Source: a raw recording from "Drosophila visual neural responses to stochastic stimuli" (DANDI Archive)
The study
The authors image neurons of the motion-detection circuit in the optic lobe of living fruit flies by two-photon microscopy, and manipulate single cell types to ask how the timing of excitatory and inhibitory inputs sets the speed tuning of the direction-selective cells T4 (light edges) and T5 (dark edges).

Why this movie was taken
It is one of many recordings across genotypes, not chosen for what it shows, and may be uneventful. This female fly has synaptic output of the amacrine cell CT1, an inhibitory input to T4, blocked by tetanus toxin. T4 and T5 express GCaMP6f (brighter when calcium rises; 930 nm excitation). Left: fluorescence at fixed contrast. Right: dF/F against each pixel's 25th percentile in the clip, black -66.1% to white +437.4%, dim pixels damped. The clip has 195 frames, 0 to 59.69 s, about 0.31 s apart, each averaging 4 raw frames (raw 1-780 of 12762). Times assume 13 Hz; a series header says 3 Hz, taken to be an error. Stored frames appear already motion-corrected, so black margins and jumps can occur; 1 px smoothing, enlarged 2x. Stripes or uniform flicker are probably stray stimulus light. Visual stimuli were used in the session, but what was shown and when is not stored. Scale not recorded; orientation may be rotated or mirrored.

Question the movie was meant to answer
With CT1 output blocked, does T4/T5 calcium signal change during the clip, and if so where and when?

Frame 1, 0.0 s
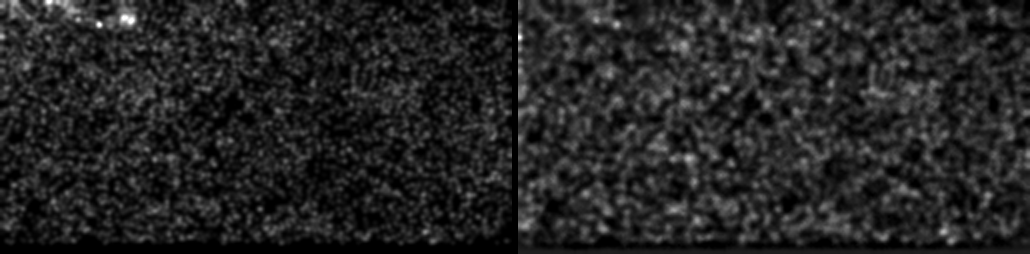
T4 and T5 are the first strongly direction-selective neurons in the fly's motion pathway, repeated in every column of the eye. From other work, T4 dendrites sit in the deepest medulla layer and T5 dendrites in the first lobula layer, and both send axons to four direction-specific lobula plate layers. Each T4 dendrite combines fast excitation from Mi1 and Tm3 with spatially offset inhibition from Mi9 on one side and Mi4, C3 and CT1 on the other, so an edge moving in the preferred direction depolarises the cell and calcium enters. CT1, a single GABAergic amacrine cell that also contacts T5, works almost column by column. Here tetanus toxin cleaves its synaptobrevin, so vesicle release should fail; the experiment asks how T4/T5 respond without that inhibition.

At the start, nearly all of the imaged tissue gives weak, grainy GCaMP6f signal, consistent with low calcium, sparse labelling or simply few photons; no neuropil layer is resolved. Only a small cluster at one corner is clearly bright, probably labelled T4/T5 processes or cell bodies. It shows no matching strong dF/F patch, so its brightness more likely reflects dense indicator or steady calcium than a response. No coordinated activity is evident yet.

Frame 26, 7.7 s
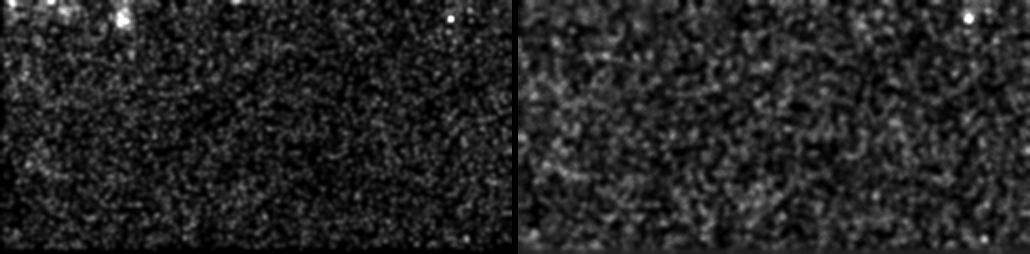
The labelled T4/T5 processes stay near their resting calcium through most of these first eight seconds, with no wave, layer or group of columns clearly brightening together. The bright cluster at the corner persists in every frame, flickering slightly without a sustained dF/F rise. This strengthens the reading that it is densely labelled tissue, or tissue with steadily raised calcium, rather than cells responding to motion.

At 7.7 s one isolated point far from the cluster is bright in both fluorescence and dF/F. It is too compact and brief for a group of columns, so a noise or detector event is likely. The neuropil around it, however, is also just above its earlier level, and a faint, broad brightening lies at the cluster-side border, barely above noise. T4/T5 cells there may be starting to respond, but one frame cannot separate this from photon noise.

Losing CT1 output has therefore not produced visible runaway or synchronised activity here. With so few photons, weak responses could be missed, and a quiet spell may simply mean no effective stimulus was shown.

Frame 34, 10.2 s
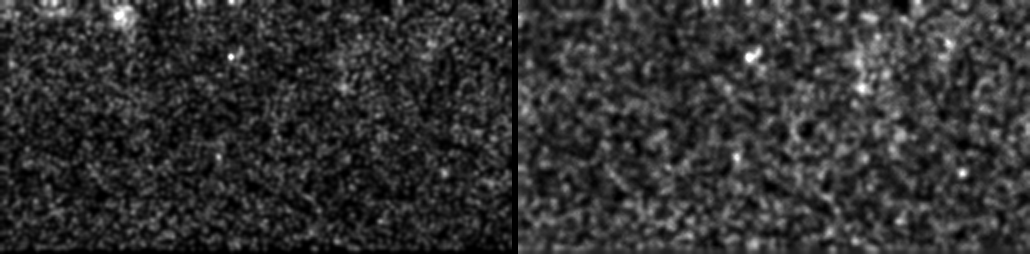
A group of T4/T5 processes now raises its calcium together, the first convincing activity in this clip. At the tissue edge far from the steady cluster, neuropil around the 7.7 s point keeps rising from 8.0 s in both fluorescence and dF/F, peaks near 9.2 s and stays above half its peak for about a second and a half. From 9.8 s a second patch appears nearer the cluster and is clear at 10.2 s, while the first is weaker but still present. Activity therefore creeps toward the cluster's side. The cluster stays in place, which argues against a sideways shift of the brain.

Meanwhile a faint glow climbs across the whole field from about 8 s, equally over bright and dim tissue, and other flies in this dataset show it at the same times. It is probably stray stimulus light, not calcium, and suggests that the display is brightening. An advancing light edge recruiting T4 cells in neighbouring columns is a reasonable guess, but the stimulus is not recorded, T4 and T5 cannot be separated by label, and CT1 loss cannot be credited.

The isolated point itself was gone by 8.0 s, and others flash for single frames, so noise is likelier than terminal firing.

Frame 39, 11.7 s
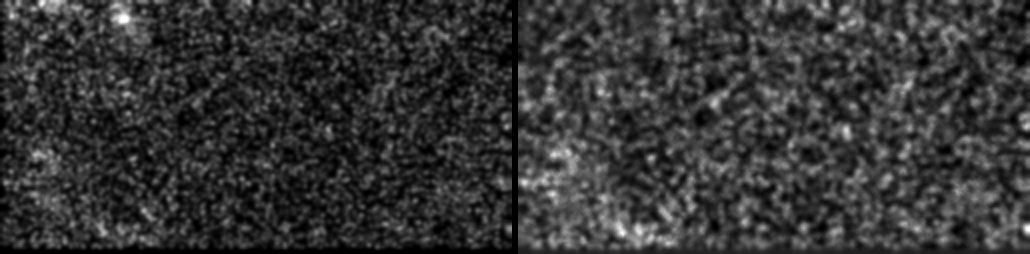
A different group of T4/T5 processes begins to raise its calcium at the end of this interval, on the cluster's side of the tissue but at the opposite edge. The patch that was creeping toward the cluster at 10.2 s is still present at 10.5 s, weakens at 10.8 s and is near baseline by 11.1 s. At 11.4 s a compact focus then brightens at the other end of the field. By 11.7 s that focus has dimmed, while a broader, weaker patch around it has risen in both fluorescence and dF/F. Neighbouring processes are probably being recruited as the first ones decay, but two frames cannot establish a direction.

The first patch died out far from this site and no activity bridges the gap, so these are probably separate local responses, perhaps columns or layers driven by different parts of the scene. The even background glow keeps rising, so the display is probably still brightening and the same stimulus could drive both. The cluster stays in place but looks more diffuse at 11.7 s, so a small focal shift could contribute. Calcium activity remains local and brief despite the CT1 block.

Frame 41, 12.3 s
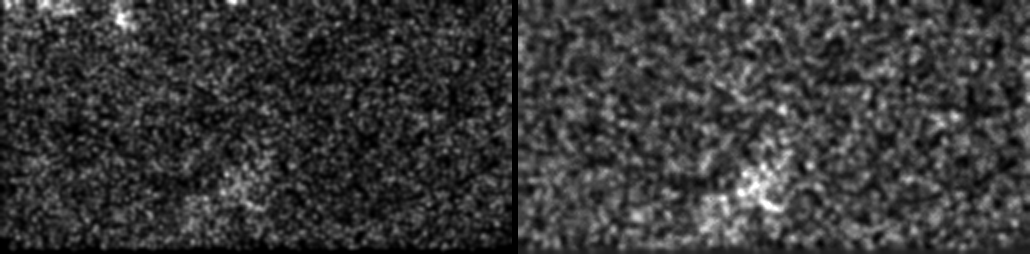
The T4/T5 response is now travelling through the neuropil. Processes active at 11.7 s, at the edge opposite the steady cluster, have quietened by 12.0 s, while a patch farther into the tissue brightens in both fluorescence and dF/F. By 12.3 s the strongest calcium has moved on again, nearer mid-tissue, leaving a weaker trail where the 12.0 s patch was. New processes are therefore rising as earlier ones decay, and the trail probably reflects calcium clearance and GCaMP6f's slow decay.

Since T4/T5 arrays preserve the map of visual space, the simplest guess is an edge crossing the receptive fields of successive columns. The stationary cluster argues against a brain shift, and the compact patch does not look like a light-leak stripe. I said at 11.7 s that two frames could not give a direction; three frames now do, although a link to the 10.2 s patch remains unsupported. The response stays local despite the CT1 block, so other inputs may suffice to confine it.

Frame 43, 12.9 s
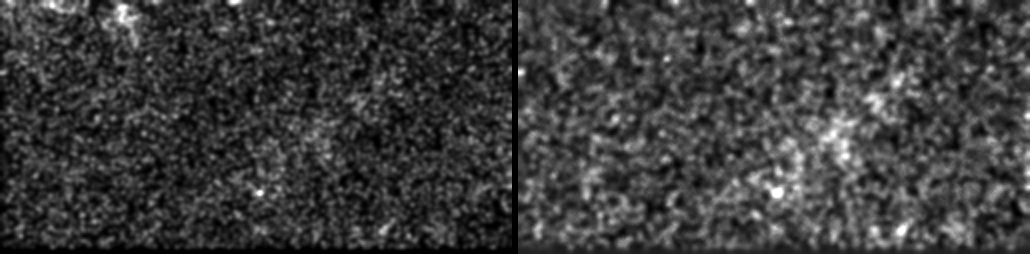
The T4/T5 response keeps travelling, now past mid-tissue toward the side away from the steady cluster. At 12.6 s the active patch is broader, with its strongest calcium ahead of the 12.3 s focus. By 12.9 s those processes have mostly dimmed, and new foci have risen farther along in both fluorescence and dF/F. With the foci since 11.7 s they form one oblique path, probably a retinotopic strip within a single T4/T5 layer, though no layer boundary is resolved. Successive recruitment and decay still fits an edge crossing neighbouring columns.

The leading foci are fainter and more fragmented at 12.9 s, perhaps because fewer processes lie in focus or the drive is weaker. The very bright point in the fading trail appears only at 12.9 s and is probably noise. The cluster holds its place, so tissue drift does not explain the travel. Even with CT1 blocked, activity remains ordered and brief, but a control is needed to judge its tuning.

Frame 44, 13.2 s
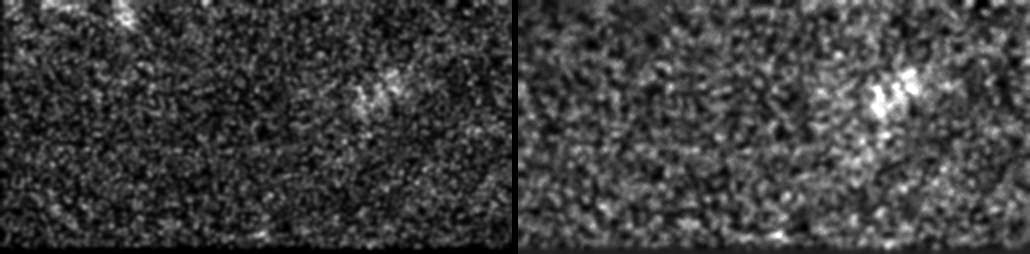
The T4/T5 processes at the front of the travelling response now reach strong calcium, while those behind them fall back. The leading foci, faint at 12.9 s, brighten in place in both fluorescence and dF/F by 13.2 s, and the broader patch nearer mid-tissue shrinks to a weak, scattered remnant. Fixed processes are therefore rising and decaying in sequence, as expected if an edge reaches the receptive fields of successive columns and opens calcium entry in each set of cells in turn.

This corrects my suggestion of weaker drive or poorer focus at the front: those cells were probably just early in their rise, or the indicator was still catching up. The active patch consists of several compact foci with dimmer gaps, perhaps separate terminals or dendritic clumps, though noise could also break it up.

The very bright point in the trail is gone, supporting noise. With CT1 blocked, the response remains confined and sequential, with the steady cluster still in place.

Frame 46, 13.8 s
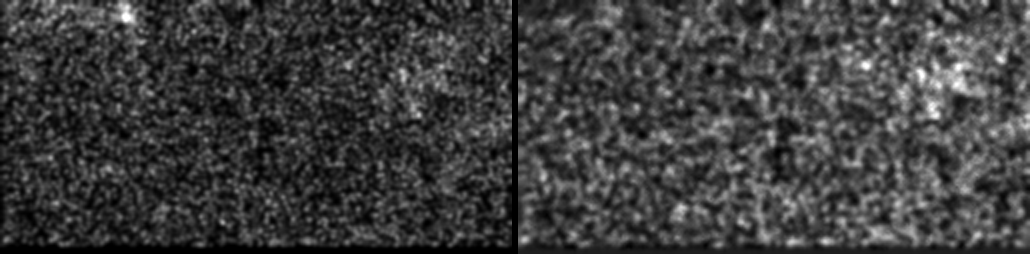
The travelling T4/T5 response is now weakening as it moves farther from the steady cluster. The strong foci of 13.2 s stay active at 13.5 s, when the calcium peak shifts to the leading ones and fainter processes join ahead of them along the same oblique path, in both fluorescence and dF/F. By 13.8 s the rearmost foci have fallen close to background, leaving a looser, dimmer group that reaches farther forward.

A second, weaker strip of processes also becomes active. It runs roughly parallel to the first, nearer the edge opposite the cluster: a streak lights there at 13.5 s, and by 13.8 s a patch has risen farther along it at the far border. The same stimulus may be reaching a second retinotopic array, such as another layer, slightly later.

Calcium entry has probably ended in the rear cells of the main strip, where calcium stays above half its peak for only one or two frames. The weaker front could mean that the edge is leaving the receptive fields of the imaged cells, that fewer labelled processes lie in focus, or that these cells are still early in their rise. Prompt decay despite the CT1 block shows no prolonged calcium plateau, but whether it is slower than normal needs a control.

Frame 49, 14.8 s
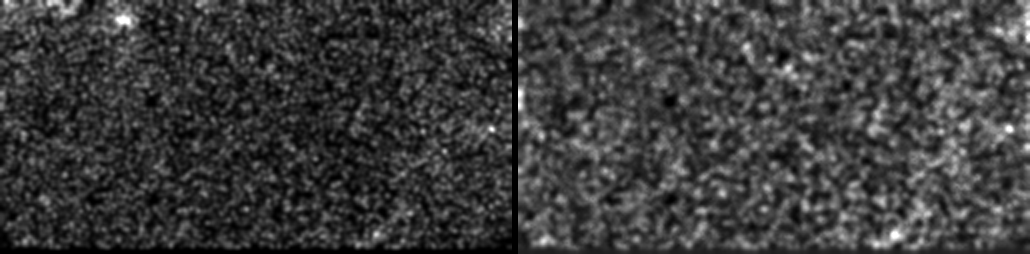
The travelling T4/T5 response reaches the border of the imaged tissue and dies down there. By 14.2 s the processes that led at 13.8 s are fading, and others farther along the same oblique path, at the tissue edge away from the steady cluster, rise strongly in both fluorescence and dF/F. They stay active at 14.5 s and have roughly halved by 14.8 s. The weaker front at 13.8 s was therefore not the end of the response: as at 12.9 s, strong calcium followed farther along.

The parallel strip nearer the opposite edge is active at the same time. It forms an oblique band at 14.2 s, peaks near the border at 14.5 s and is still clear at 14.8 s, so at least two bands of T4/T5 processes respond to this stimulus, probably in different layers or neuropils. The background glow stopped rising at about 13.5 s, as expected if an edge has nearly finished crossing the display; an edge leaving the receptive fields of the imaged cells would explain the end of the main sweep.

The cluster shifts slightly and more bright tissue appears beside it, so movement may contribute a little. The isolated point at 14.8 s is too brief to call a response.

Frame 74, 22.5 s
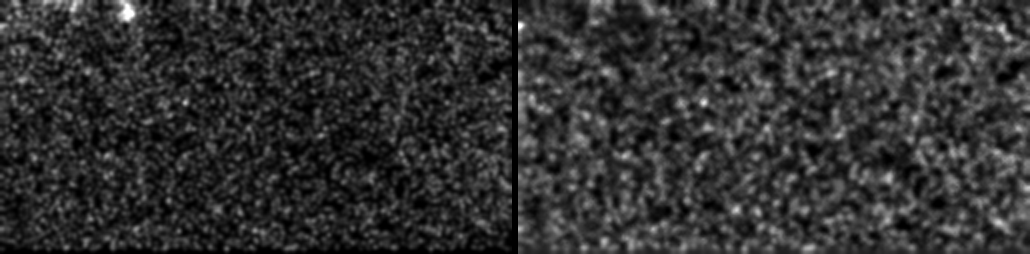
Most T4/T5 processes settle back to resting calcium over this interval, but those at the far border are slow to do so. The parallel strip nearer the edge opposite the cluster stays active at its border end until about 15.7 s. The compact patch where the main sweep ended rises again at 16.0 s and stays above baseline, fluctuating, until about 17.5 s, with weaker flickers to about 19.5 s. Elsewhere no column group or layer brightens through 22.5 s.

Cells along the middle of the path had returned to baseline within a second, so this lingering is local. An edge stopping near the limit of the display, a second stimulus there, or labelled tissue moving in and out at the border could each explain it; the steady cluster shifts and changes shape a little. One lingering patch does not show that the CT1 block prolongs calcium.

The even background glow stays high until about 20.5 s and then starts to fall without any visible T4/T5 response yet. If it is stray display light, the cells were silent through steady bright light, as expected of motion detectors that respond to moving edges rather than to brightness itself.

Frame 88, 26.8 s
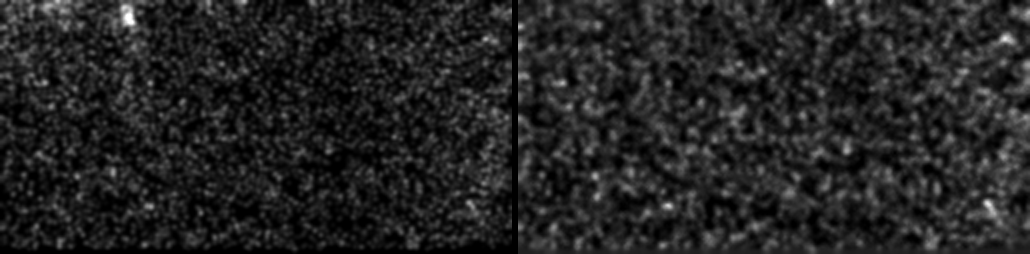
T4/T5 processes respond again after several quiet seconds, and the activity travels along the same course and in the same direction as the 11.4-14.8 s sweep, but weakly. At 23.7 s a patch brightens at the edge opposite the steady cluster, on the cluster's side. By 24.0-24.6 s the calcium peak lies nearer mid-tissue, by 24.9 s past it, and at 25.5-26.2 s new foci rise in turn toward the far border. The parallel strip nearer the opposite edge follows at 25.8-26.8 s. Successive recruitment and decay again fit an edge crossing neighbouring columns.

This time the even background glow is falling, from about 21 s to its low level near 27 s. If it is stray display light, the display was darkening, so a dark edge driving T5 cells is the likeliest stimulus. T4 and T5 cells tuned to one direction send axons to the same lobula plate layer (PMC5582866), which would put light and dark responses on one path.

A registration margin shows that the brain moved at about 23-26 s, so a focal shift could weaken the response or add the diffuse patch beside the cluster, but would not produce ordered travel. Despite the CT1 block, calcium falls within about a second.

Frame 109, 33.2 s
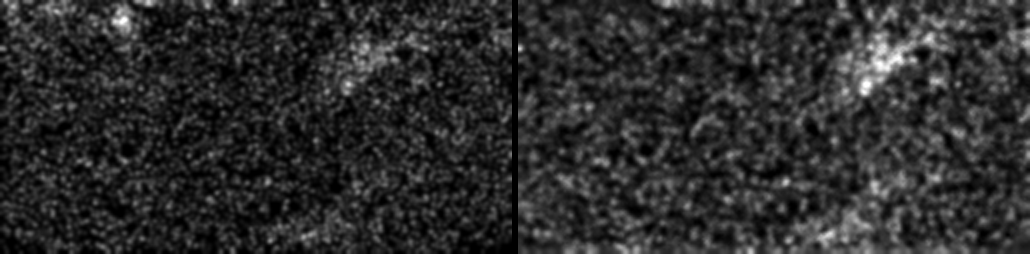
Two separate groups of T4/T5 processes raise their calcium together, and both spread from the far border toward the steady cluster's side. All the neuropil stays at baseline until 32.0 s. At 32.3 s processes at the far border brighten first, and by 32.6-32.9 s activity runs along the strip near the edge opposite the cluster. A second group starts at the far corner of the cluster's edge at 32.6 s and by 33.2 s forms a strongly active elongated strip, still well past mid-tissue from the cluster, while the lower strip remains weaker. The peak of each group has moved inward over these frames, so the direction is the reverse of the earlier sweeps.

The even background glow begins to rise at 32.3 s, with the first response. If it is stray display light, a light edge is again entering the display, this time from the other side, and T4 cells should carry the response. The two strips could lie in different layers or neuropils that the same stimulus excites. The cluster shifts too little to explain the travel, though a focal shift could contribute.

The quiet before this response again shows no sustained activity under the CT1 block.

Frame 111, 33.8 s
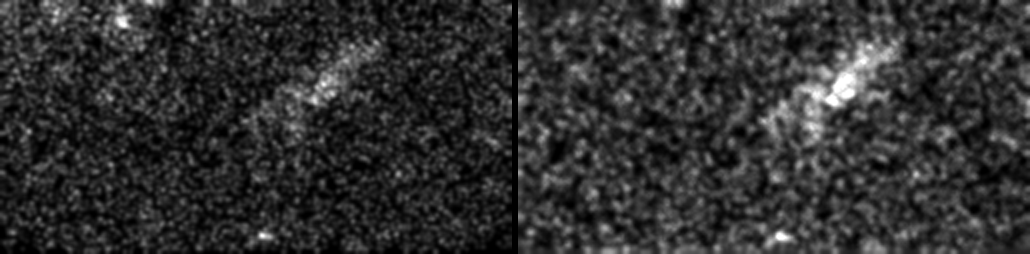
The T4/T5 response travels on, back toward the steady cluster's side, against the direction of the 11.4-14.8 s sweep. The strip active at 33.2 s strengthens sharply in both fluorescence and dF/F by 33.5 s while extending toward mid-tissue. By 33.8 s its far end has dimmed, its calcium peak has moved on, and weaker processes have joined ahead. The cluster barely shifts, so recruitment and decay explain the travel better than brain movement.

The strip does not lie on the earlier path. It runs parallel to it, on the cluster's side and separated by roughly 6-11% of the imaged width, about ten times the brain's displacement. The processes of the first sweep stay at baseline now. Each T4/T5 subtype prefers one direction and sends axons to its own lobula plate layer, with opposite directions in neighbouring layers (PMC5582866), so two adjacent layers of terminals are the likeliest explanation, though no anatomical boundary is visible. With CT1 blocked, these cells thus still seem to separate opposite directions; how sharply compared with normal cannot be judged.

The weaker patch at the opposite edge fades by 33.5 s. A compact focus there at 33.8 s appears in one frame and may be noise.

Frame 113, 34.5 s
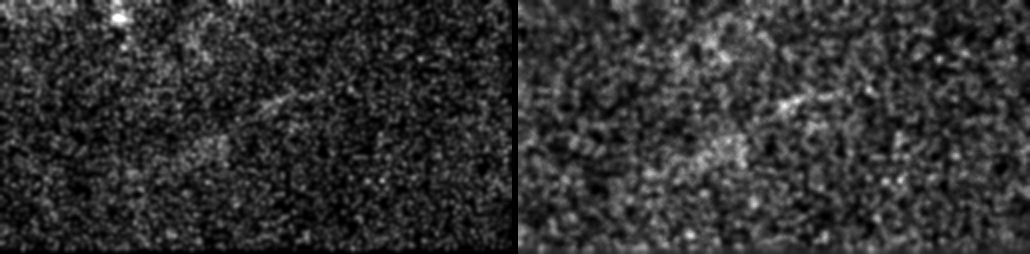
The T4/T5 response continues toward the steady cluster's side and crosses mid-tissue while weakening. By 34.2 s the processes that peaked at 33.8 s have dropped to a modest trail, and the calcium peak is a compact focus farther along. By 34.5 s that focus has faded to a thin, weak line, while a broader, dimmer patch has risen ahead of it in both fluorescence and dF/F. The course runs beside the 11.4-14.8 s path rather than on it, so a different set of processes is carrying the reverse motion through the same stretch of retinotopic map. The weak front may be early in its rise, as at 12.9 s.

A separate diffuse patch appears beside the cluster, faintly at 34.2 s and clearly at 34.5 s. It could be another group of columns responding, but the cluster changes shape slightly, so a focal shift is possible. The background glow is still rising, as expected if a light edge is part-way across the display.

The compact focus at the opposite edge is gone by 34.2 s, making noise likelier than a terminal continuing the sequence. Calcium again decays quickly behind the front despite the CT1 block.

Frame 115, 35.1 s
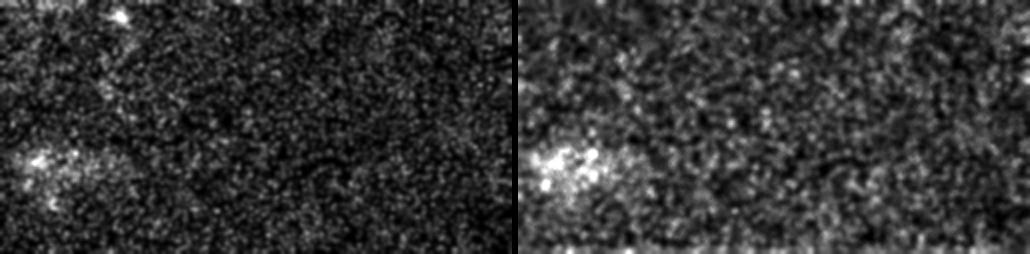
The T4/T5 response runs on to the cluster-side border of the imaged tissue, well away from the cluster itself, and calcium there rises strongly. The thin line and most of the broad patch from 34.5 s are gone by 34.8 s, when a modest patch stands farther along. By 35.1 s that patch has dropped in turn, and a larger group with several intense foci is active near the border in both fluorescence and dF/F. The last two steps are about equal, as expected if an edge crosses a retinotopic map at steady speed, though the stimulus remains a guess.

The weak front at 34.5 s was therefore not a failing response. The border processes may be more densely labelled, better in focus or more strongly driven. The cluster holds its place, so sideways drift does not explain the advance.

The diffuse patch beside the cluster is weaker at 34.8 s and largely gone by 35.1 s, so if it is a response it is as brief as the main one and rises alongside it. With CT1 blocked, rear processes still fall within a frame or two.

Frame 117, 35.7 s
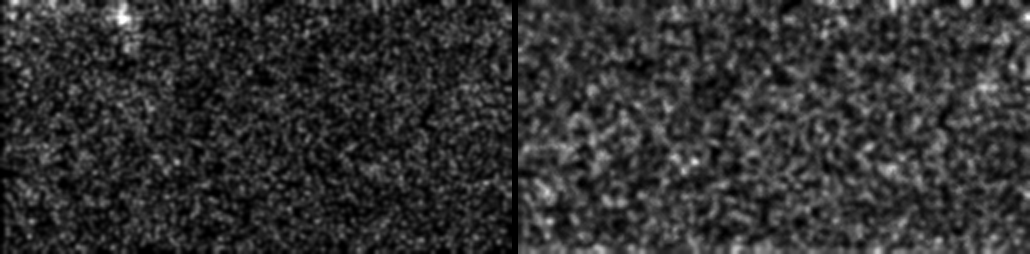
The T4/T5 response ends at the cluster-side border, with calcium falling in place rather than passing to new processes. The group active at 35.1 s is still strong at 35.4 s, at nearly nine tenths of its peak, and by 35.7 s both fluorescence and dF/F there are back near the surrounding level. Calcium entry has probably stopped, leaving extrusion and GCaMP6f unbinding to set a decay that takes about one frame, at the limit of this sampling.

The background glow has not yet reached its later high level at 35.7 s. If it is stray display light, the light edge is still on the display when this response ends, so the edge has more likely left the receptive fields of the imaged cells than stopped moving. The front could also have continued outside the view.

The steady cluster remains bright with only a small change in shape, so loss of focus is an unlikely cause. A faint focus far from the old patch at 35.7 s is too weak to call continued travel. With CT1 blocked, the border group shows no calcium plateau, but only a control could show whether its decay is normal.

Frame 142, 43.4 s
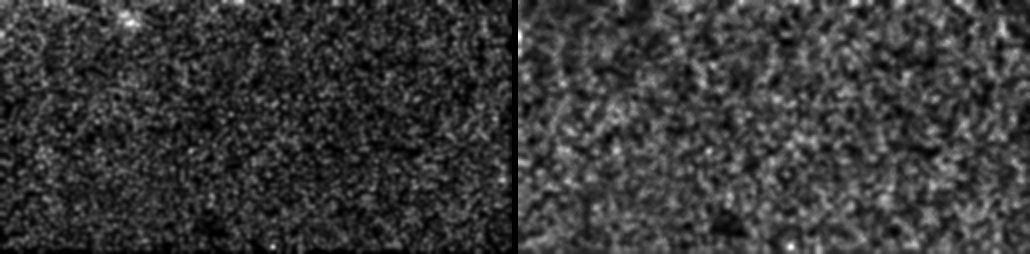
The T4/T5 processes are nearly silent for almost eight seconds after the second sweep. The one exception is a faint band at 36.0-37.2 s on the strip nearer the edge opposite the steady cluster, far from where the sweep ended; it barely exceeds noise. From about 37.5 to 43.4 s no group of columns brightens together in fluorescence or dF/F.

The even background glow finishes rising at about 37.5 s and then stays high and steady. If it is stray display light, the edge had crossed the display and left it uniformly bright. The cells' silence is then expected, because T4 and T5 respond to moving edges and not to constant light, and the faint band may be the last columns the edge reached.

Activity therefore comes in separate bouts tied to periods of changing light, which favours visual stimulation over spontaneous firing. Losing CT1 output leaves no visible rebound or sustained discharge.

A small focus at 42.2 s and a bright point at the tissue edge at 43.4 s are probably noise. The steady cluster is dimmer and slightly displaced at 43.4 s, so a small brain movement or focal shift is likelier than a calcium change there.

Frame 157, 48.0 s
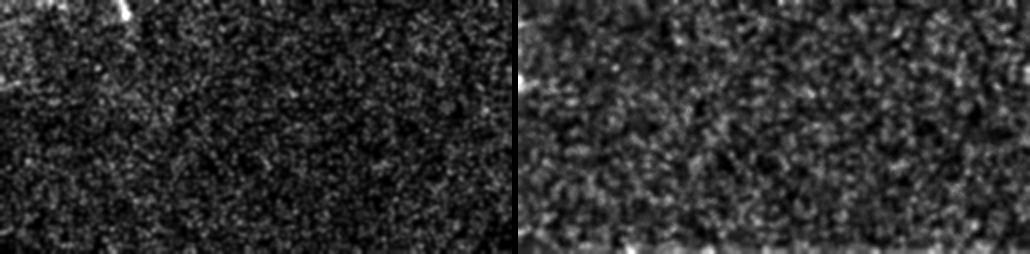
T4/T5 processes respond again after the long silence, and the activity once more sweeps toward the steady cluster's side. It begins faintly at the far corner of the cluster's edge at 44.9 s. By 45.2-45.8 s that group and a second one near the opposite edge are active at the far side in both fluorescence and dF/F. The first then advances without a break as a thin oblique band: it reaches mid-tissue by 46.2-46.5 s, has its brightest foci beyond it at 46.8 s, broadens on the cluster's side at 47.1 s, lies closer to the border at 47.4 s and is near baseline by 48.0 s.

The band lies on the strip used at 33.2-35.4 s, not on that of the sweeps in the other direction, so the same direction-specific array is probably responding. The even background glow falls this time, gradually from about 45.5 s and steeply after 47 s. If it is stray display light, the display was darkening and T5 cells should carry this response, sharing a layer with the T4 cells of the same preferred direction.

Calcium is weaker than at 33 s, perhaps through weaker drive or focus, since brain position shifts slightly. Despite the CT1 block, activity again clears within about a second.

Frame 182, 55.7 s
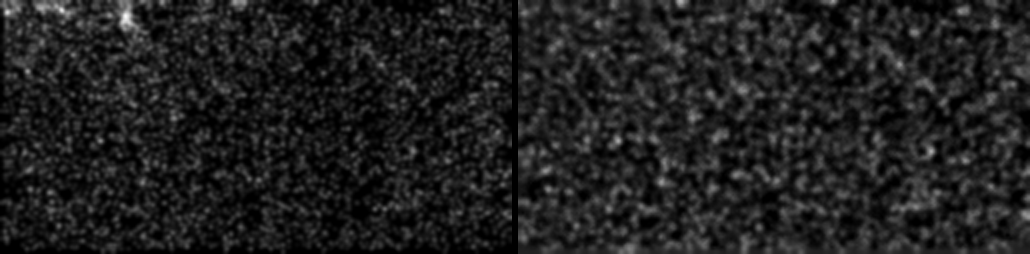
The T4/T5 processes rest again for nearly eight seconds: from 49.2 to 55.7 s no column group or layer brightens together in fluorescence or dF/F, and nothing continues the response that faded by 48.0 s. Calcium entry has therefore probably stopped, and I see no rebound despite the CT1 block.

The faint, widespread haze at 48.0 s keeps falling until about 52 s and then stays low. It drops by the same amount over bright and dim tissue, which calcium clearing from labelled cells would not do, so it is stray light rather than physiology. If it comes from the display, a dark edge was still completing its crossing after the imaged cells had stopped responding, and the later silence belongs to a uniformly dark screen.

Since 11.4 s, bouts have begun roughly 9 to 13 s apart, each during a rise or fall of this glow, so the silences are probably gaps between moving edges. The brain shifts around 50.5 s, as a registration margin shows, and the steady cluster changes shape slightly but persists.

